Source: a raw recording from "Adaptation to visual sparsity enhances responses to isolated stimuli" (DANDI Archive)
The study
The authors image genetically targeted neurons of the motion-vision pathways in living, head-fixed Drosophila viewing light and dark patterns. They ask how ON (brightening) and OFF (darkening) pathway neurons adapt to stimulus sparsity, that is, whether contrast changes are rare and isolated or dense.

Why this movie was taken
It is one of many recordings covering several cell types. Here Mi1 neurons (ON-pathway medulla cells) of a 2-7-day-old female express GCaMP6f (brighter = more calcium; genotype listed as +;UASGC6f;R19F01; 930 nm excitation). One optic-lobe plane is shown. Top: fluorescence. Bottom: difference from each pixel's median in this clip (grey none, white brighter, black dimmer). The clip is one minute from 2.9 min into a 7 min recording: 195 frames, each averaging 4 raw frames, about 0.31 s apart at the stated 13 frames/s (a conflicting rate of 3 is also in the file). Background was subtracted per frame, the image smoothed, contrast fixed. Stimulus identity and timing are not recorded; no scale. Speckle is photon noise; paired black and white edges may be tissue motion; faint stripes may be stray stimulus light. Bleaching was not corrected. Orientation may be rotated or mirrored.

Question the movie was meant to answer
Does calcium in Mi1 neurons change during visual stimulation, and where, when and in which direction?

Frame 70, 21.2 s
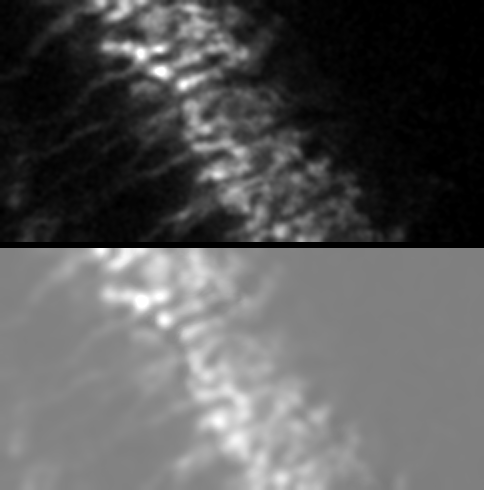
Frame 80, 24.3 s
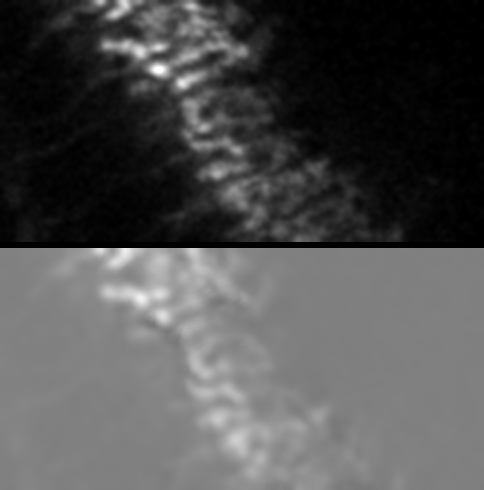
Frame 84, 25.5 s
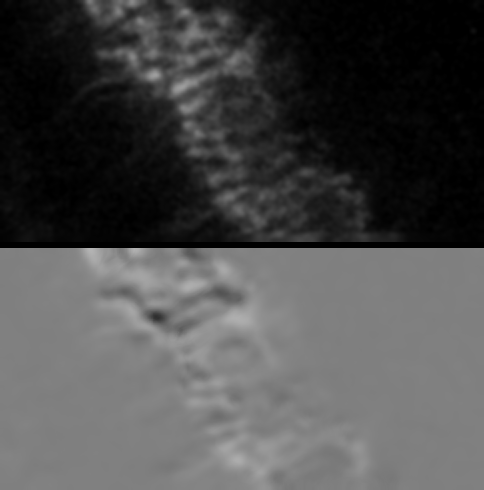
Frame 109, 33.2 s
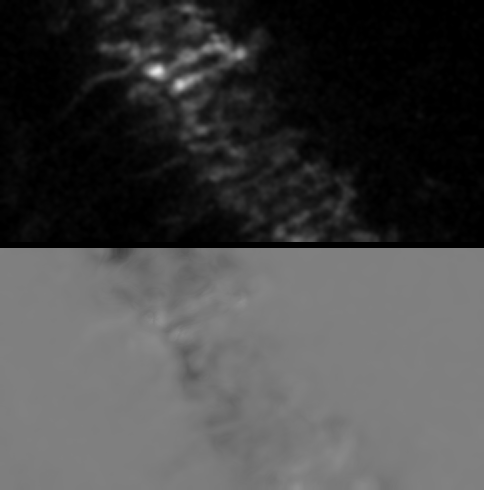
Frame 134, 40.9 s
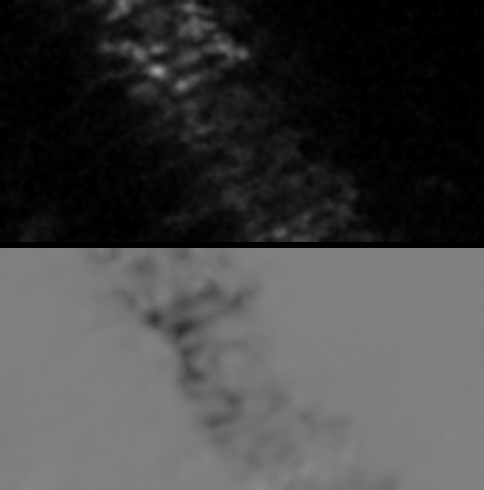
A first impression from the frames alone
Probable calcium collapses across many columns in a fast phase and then a slow one, and stays low. Seen: arbors and neurites lose similar fractions from 24.0 to 24.9 s while the branches keep their plateau layout. A second decline runs unevenly from about 29 to 36 s, after which the band stands at about a quarter of the plateau or less. Faint structures outside the arbors keep most of their brightness, and the signal had risen earlier, so lost excitation or bleaching alone fits poorly. Known: Mi1 is freed from inhibition by light, and behavioural state can modulate ON-pathway neurons. Inference: the first phase could be a step to darkness. The second is much slower than GCaMP6f decay, so it may be adaptation or withdrawal of a modulator that sets Mi1 baseline excitability. Slow baseline movement of this size could be mistaken for stimulus adaptation in the study's comparison.

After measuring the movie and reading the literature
Fly visual neurons' calcium collapses in two phases
In one fly, once in one minute, the calcium signal across a sheet of light-sensitive Mi1 neurons stayed high for over ten seconds, dropped about 40% in little over a second, and then declined unevenly to about a fifth; the movie cannot say whether the screen or the fly's own state caused it.

The cause is untested: there is no stimulus log, no structural marker, no leg film, and no other movie from the same minute. What follows is one event in one fly.

Mi1 cells are ON-pathway neurons of the fly medulla. Their GCaMP6f signal stood almost flat from 12.6 to 23.7 s, then collapsed. It fell to 0.59 of plateau by 25.2 s, paused at 26-28 s, and declined from about 29 to 36 s to roughly a fifth. The first reader's description holds, except that neurites lost more than arbors.

About half of the loss (53%) happened while fine structure still matched the plateau at 0.93-0.98; the first tissue jerk followed at 25.5 s. Eight of ten faint spots outside the band kept at least 0.70 of their brightness, against a median of 0.25 for 61 arbor windows. Against this, several spots lie near the noise floor, one fell to 0.32, and the diffuse background halved. Excitation loss is unlikely, not impossible. Later focus changes may add to the slow phase.

Could processing have made it? Averaging four raw frames blurs the fast phase to about 0.3 s resolution but cannot create a 40% fall. Background subtraction removes tens of units, not thousands; contrast was fixed, and ceiling pixels were few. It is a single plane, so z-shift remains. The one-minute excerpt hides whether the fall recurs.

The fast fall reached the lower band 0.35 s before the upper, outside a no-lag null of about 0.13 s. In two control flies 0 of 18 flashes show that lag in that direction, though 2 of 18 show one as large in the other. A moving edge would fit; it is one event. The slow phase is steeper locally than on average (0.59 against null 0.44-0.48), and 21 of 136 sub-regions held near 0.7 until about 32 s before dropping. But drop times were no more spread than chance (1.54 s, null 0.92-1.54), so I do not claim independent column-by-column drop-out.

Phase 1 kinetics fit a visual offset (tau 0.5 s; flashes 0.3-0.8 s). Against a visual origin, the clip has no flash-like transients, and Mi1 relaxes within 2 s of a light step (PMC6845231, a check, the nearest paper opened). Sustained luminance signals in L1 (PMC8967382) could support a long baseline. Frequent tissue motion appears after the fall, the wrong order for simple loss of arousal; octopamine is untested.

None of five other movies repeats it. The source's full text was unavailable; its abstract does not mention it. This is a real, large fall of undetermined cause.

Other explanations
1. Internal or behavioural state, or loss of a modulator (about 0.3 for phase 2). For: no clear stimulus transients; motion is rare before 24 s and frequent after. Motion-baseline correlation -0.74, but that index rises when the image dims. Against: activity-linked octopamine would be expected to raise activity as movement begins (established knowledge). Tissue motion is not walking. Octopamine untested.
2. Focus or z-shift (main cause about 0.07; contributor to phase 2 about 0.5). For: the best template changes after 25.5 s, motion dips recur. Against: about 53% of the loss comes before the first dip; frames at 26.5-28 s match the layout of 0-11 s (about 0.93-0.95) yet are dimmer than 5-11 s (about 1,700 against 2,250).
3. Lost excitation or bleaching (about 0.03). Against: off-arbor spots, unequal losses, signal rose first. For: the diffuse off-band mean halved, though this may be out-of-focus arbor light.
4. Processing or display (about 0.01). See full report.
5. Recovery from an abnormal depolarised state (about 0.05). Fits a flat plateau; untestable here.

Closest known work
Nearest: PMC6845231 (passages opened). Mi1 GCaMP6f, 5 s full-field flashes; ON peak then plateau within 2 s. Same cell and indicator. Left as new, in one fly: a plateau over 10 s that falls in a fast and then a slow phase, stimulus unknown.
PMC8967382 (passages opened): L1, the main Mi1 input, has sustained calcium varying inversely with luminance over 10 s; a visual route to a long Mi1 baseline, but not recorded in Mi1.
PMC9651947 (passages opened): visual projection neurons share a response gain weakly tied to walking; different cells, gain not baseline. It cites Strother 2018 on ON-pathway state modulation, not found openly.
PMC7485980 (passages opened): serotonin gradually raises L2 calcium; different cell and direction.
PMC11450186 (passages opened): luminance gain control in Tm cells; nothing on this.
PMC4443275, PMC3810598 (search hits, not opened): octopamine alters a motion-sensitive neuron.

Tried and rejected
Stray-light stripes as a stimulus clock: only fixed structure and arbor spill. Off-band noise as an excitation gauge: indecisive, noise and diffuse mean both fell. Slow baselines in 745 and 880 between shared flashes: gap means r = -0.10, permutation p = 0.60, ten gaps, inconclusive. Staggered drop times between sub-regions, which my first draft claimed: spread not beyond the null, so withdrawn; steeper local decline kept. Selecting the three steadiest off-arbor spots: replaced by all ten. Octopamine and Mi1 searches: no open paper on Mi1 baseline.

